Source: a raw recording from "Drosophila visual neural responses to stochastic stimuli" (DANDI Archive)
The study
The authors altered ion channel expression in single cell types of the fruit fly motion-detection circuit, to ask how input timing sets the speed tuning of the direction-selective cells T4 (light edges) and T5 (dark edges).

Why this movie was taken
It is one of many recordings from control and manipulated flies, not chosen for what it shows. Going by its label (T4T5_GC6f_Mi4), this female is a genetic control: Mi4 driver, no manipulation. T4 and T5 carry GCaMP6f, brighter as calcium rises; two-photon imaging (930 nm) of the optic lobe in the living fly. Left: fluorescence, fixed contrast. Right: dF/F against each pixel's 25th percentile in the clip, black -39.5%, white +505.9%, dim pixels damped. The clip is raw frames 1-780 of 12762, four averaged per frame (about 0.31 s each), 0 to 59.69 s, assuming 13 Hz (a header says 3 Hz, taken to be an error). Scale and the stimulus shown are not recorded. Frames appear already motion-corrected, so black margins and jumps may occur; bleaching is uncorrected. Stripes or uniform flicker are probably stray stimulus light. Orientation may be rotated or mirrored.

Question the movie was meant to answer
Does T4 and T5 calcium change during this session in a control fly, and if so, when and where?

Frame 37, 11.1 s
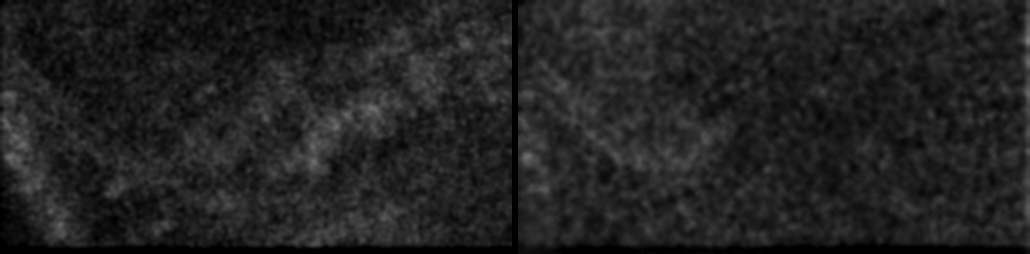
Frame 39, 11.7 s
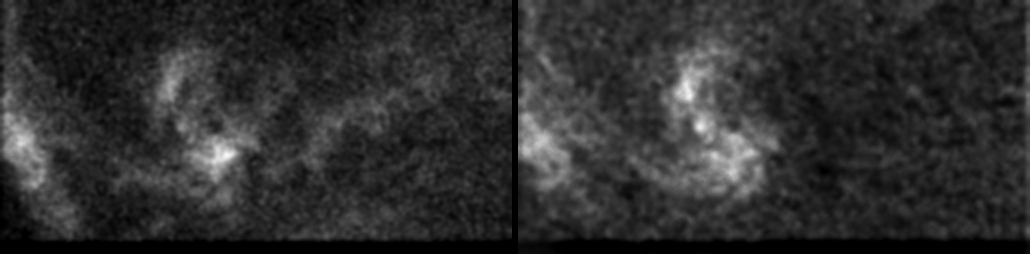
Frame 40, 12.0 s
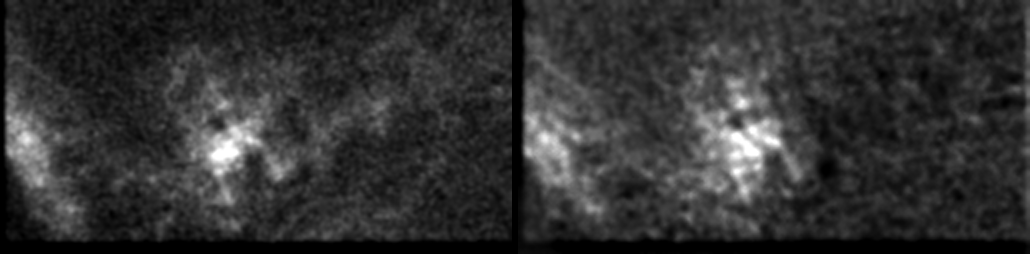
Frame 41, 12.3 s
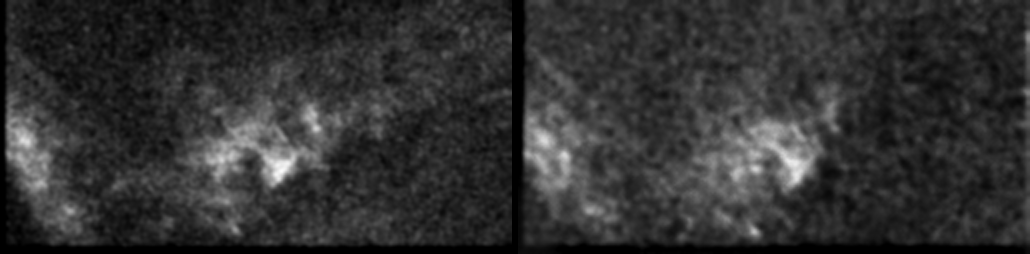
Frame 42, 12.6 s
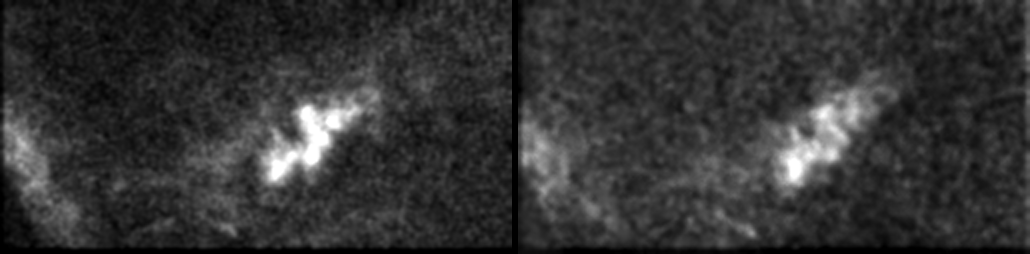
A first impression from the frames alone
Opposite sweep directions use two adjacent parallel strips, for both light polarities. Frames: the first sweep (11.4-14.5 s) ends along the main band, and the second (23.1-26.5 s) ends in its lower end. The third passes from a moderately active main band to the flank strip (35.1-35.7 s). The fourth is mainly on the flank (47.1-47.7 s), with the main band weak. So the reversal comes with a sideways shift between strips as well as a reversed order along them. Known: T4 and T5 axons sort by preferred direction into lobula plate layers, and both types share each layer. Inference: main band and flank may be neighbouring layers with opposed preferences, each taking a light-edge and a dark-edge input. The notes raise layers only in passing and do not compare the strips across all four responses. The main band still responds in the third sweep, so separation is incomplete.

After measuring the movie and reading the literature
Opposite motion directions light up neighbouring brain strips
In one living fly, light and dark edges that appear to sweep one way and then back activate neighbouring patches of motion-sensing nerve endings, as expected from the known layers of this brain region, but the sorting is partial, each sweep was seen once, and it was clear in only three of the six flies checked.

Three tests that the claim needs cannot be run here: repeats of each sweep, alignment with the stimulus, and a layer marker. One test that could be run came out against part of it: the match of light-edge and dark-edge direction maps is clear in 3 of 6 movies, weak in one and absent in two.

T4 and T5 cells report moving light and dark edges, and their terminals share lobula plate layers, one preferred direction per layer (PMC5582866). The first reader saw two parallel strips, one for each sweep direction, and took them for such layers.

Stray light suggests light, dark, light and dark edges in turn. The first two responses run left to right and the fourth right to left; the third is nearly simultaneous along the main band.

What is seen is a sideways shift in part of the field. Peaks for sweeps 1-4 are 1037, 324, 326, 166 in the lower main band and 92, 51, 224, 388 in the flank beside it, and summed or smoothed responses keep this order at equal image x. Pixels classed from the dark sweeps alone have light-sweep ratios of 5.94 and 0.83 (p=0.007); the second is only just reversed. Small image shifts, stable rest images and the direction of saturation argue against an artefact. Averaging four frames blurs timing but cannot shift signal between the strips.

Three findings narrow the claim. The upper main band barely answers dark edges (41 and 64). Its preference for the first light edge (ratio 2.4) is close to that of a far-left, light-only strip, probably T4 dendrites (2.1), so a first-sweep gain effect may explain it. The flank is a patch, not a full-length strip.

Control 15983061 has bands that differ between early and late sweeps, but its late-sweep strips do not each answer both polarities. 15983191, a manipulated fly, has adjacent zones that do. Zones with both polarities are therefore seen in 2 of 6 movies.

Neighbouring lobula plate layers remain the best explanation (about 0.75, for the lower main band, lower-left patch and flank of this movie only). Layers, cell type, direction and cause are inferred.

The source paper could not be read beyond its abstract. PMC8769539 maps the same arrangement with the same indicator, light and dark edges and 14 flies; PMC13211874 opens sessions with such edges to choose regions. Nothing established here is new, and the clip scores low.

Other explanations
1. Order or gain effect (first light edge largest, then adaptation). Explains most of the upper main ratio (2.4 against 2.1). Cannot explain the flank, which grows in S3 and S4. About 0.08 alone; likely as a contributor.
2. Different compartments (T4 or T5 dendrites against terminals). The far-left strip behaves as ON-only dendrites; the flank answers both polarities, but a mixture in the plane is possible. About 0.1 for part of the flank.
3. Different parts of the visual field rather than layers. Same-x regions disagree in preference, and time contours are roughly vertical, but columns were not mapped. About 0.08.
4. Depth or in-plane movement during a sweep. Rest images are stable, shifts about 4 px; brief depth movement is not excluded. About 0.03.
5. Stray light or display scaling. A frame-wise background was removed and patterns are local. Under 0.02.
6. Sweeps that differ in axis rather than a strict reversal. Not excluded; layers would stand but their identity would change.
The rivals overlap and do not sum to one.

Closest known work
Nearest: PMC8769539 (Henning 2022; passages opened): GCaMP6f in T4/T5 terminals, ON and OFF edges in eight directions, 14 flies, tuning mapped by lobula plate layer. Same assay and same arrangement; differs in having repeats, known directions and assigned layers. PMC5582866 (Haag 2017; passages opened): T4 and T5 share four layers by preferred direction, citing Maisak 2013. PMC5047565 (passages opened): cardinal gratings activate separate sublayers; no split by edge polarity found in those passages. PMC13211874 (passages opened): T4/T5 sessions start with ON and OFF edges for region selection, and pixels are assigned to layers A-D; likely analogous to this opening clip (inference). Left as new: nothing established; only an untested local ON-only stretch of the main band.

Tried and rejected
A straight 50-px flank strip mixed the lower-left patch with the flank and gave conflicting indices. The matched regions were chosen after seeing the maps, so they are descriptive; the shift test and held-out test do not depend on them. The shift nulls use one trial and smooth maps, so p values are approximate. Flagged frames with lost signal were zeroed in a check. In this movie they lie outside the four responses, but in others some fall within sweep windows (15982537: 27-28; 15983061: 32-37; 15982699: 40, 154; 15983191: 36-37, 40-41, 80, 115-117), so those sweeps are incomplete; this corrects my first draft, which named only 15983061. 15982537 has earlier responses and sparse dark-edge signal; no layer claim.
Raw data handling: four frames are averaged (0.31 s), which blurs order within a sweep and may be why S3 looks simultaneous; it cannot move signal between strips 70-80 px apart. The clip is a single plane, not a projection. It is frames 1-780 of 12762, so an excerpt of one trial per sweep: it cannot show repeatability. The analysis used the decoded fluorescence panel, which saturates in S1.

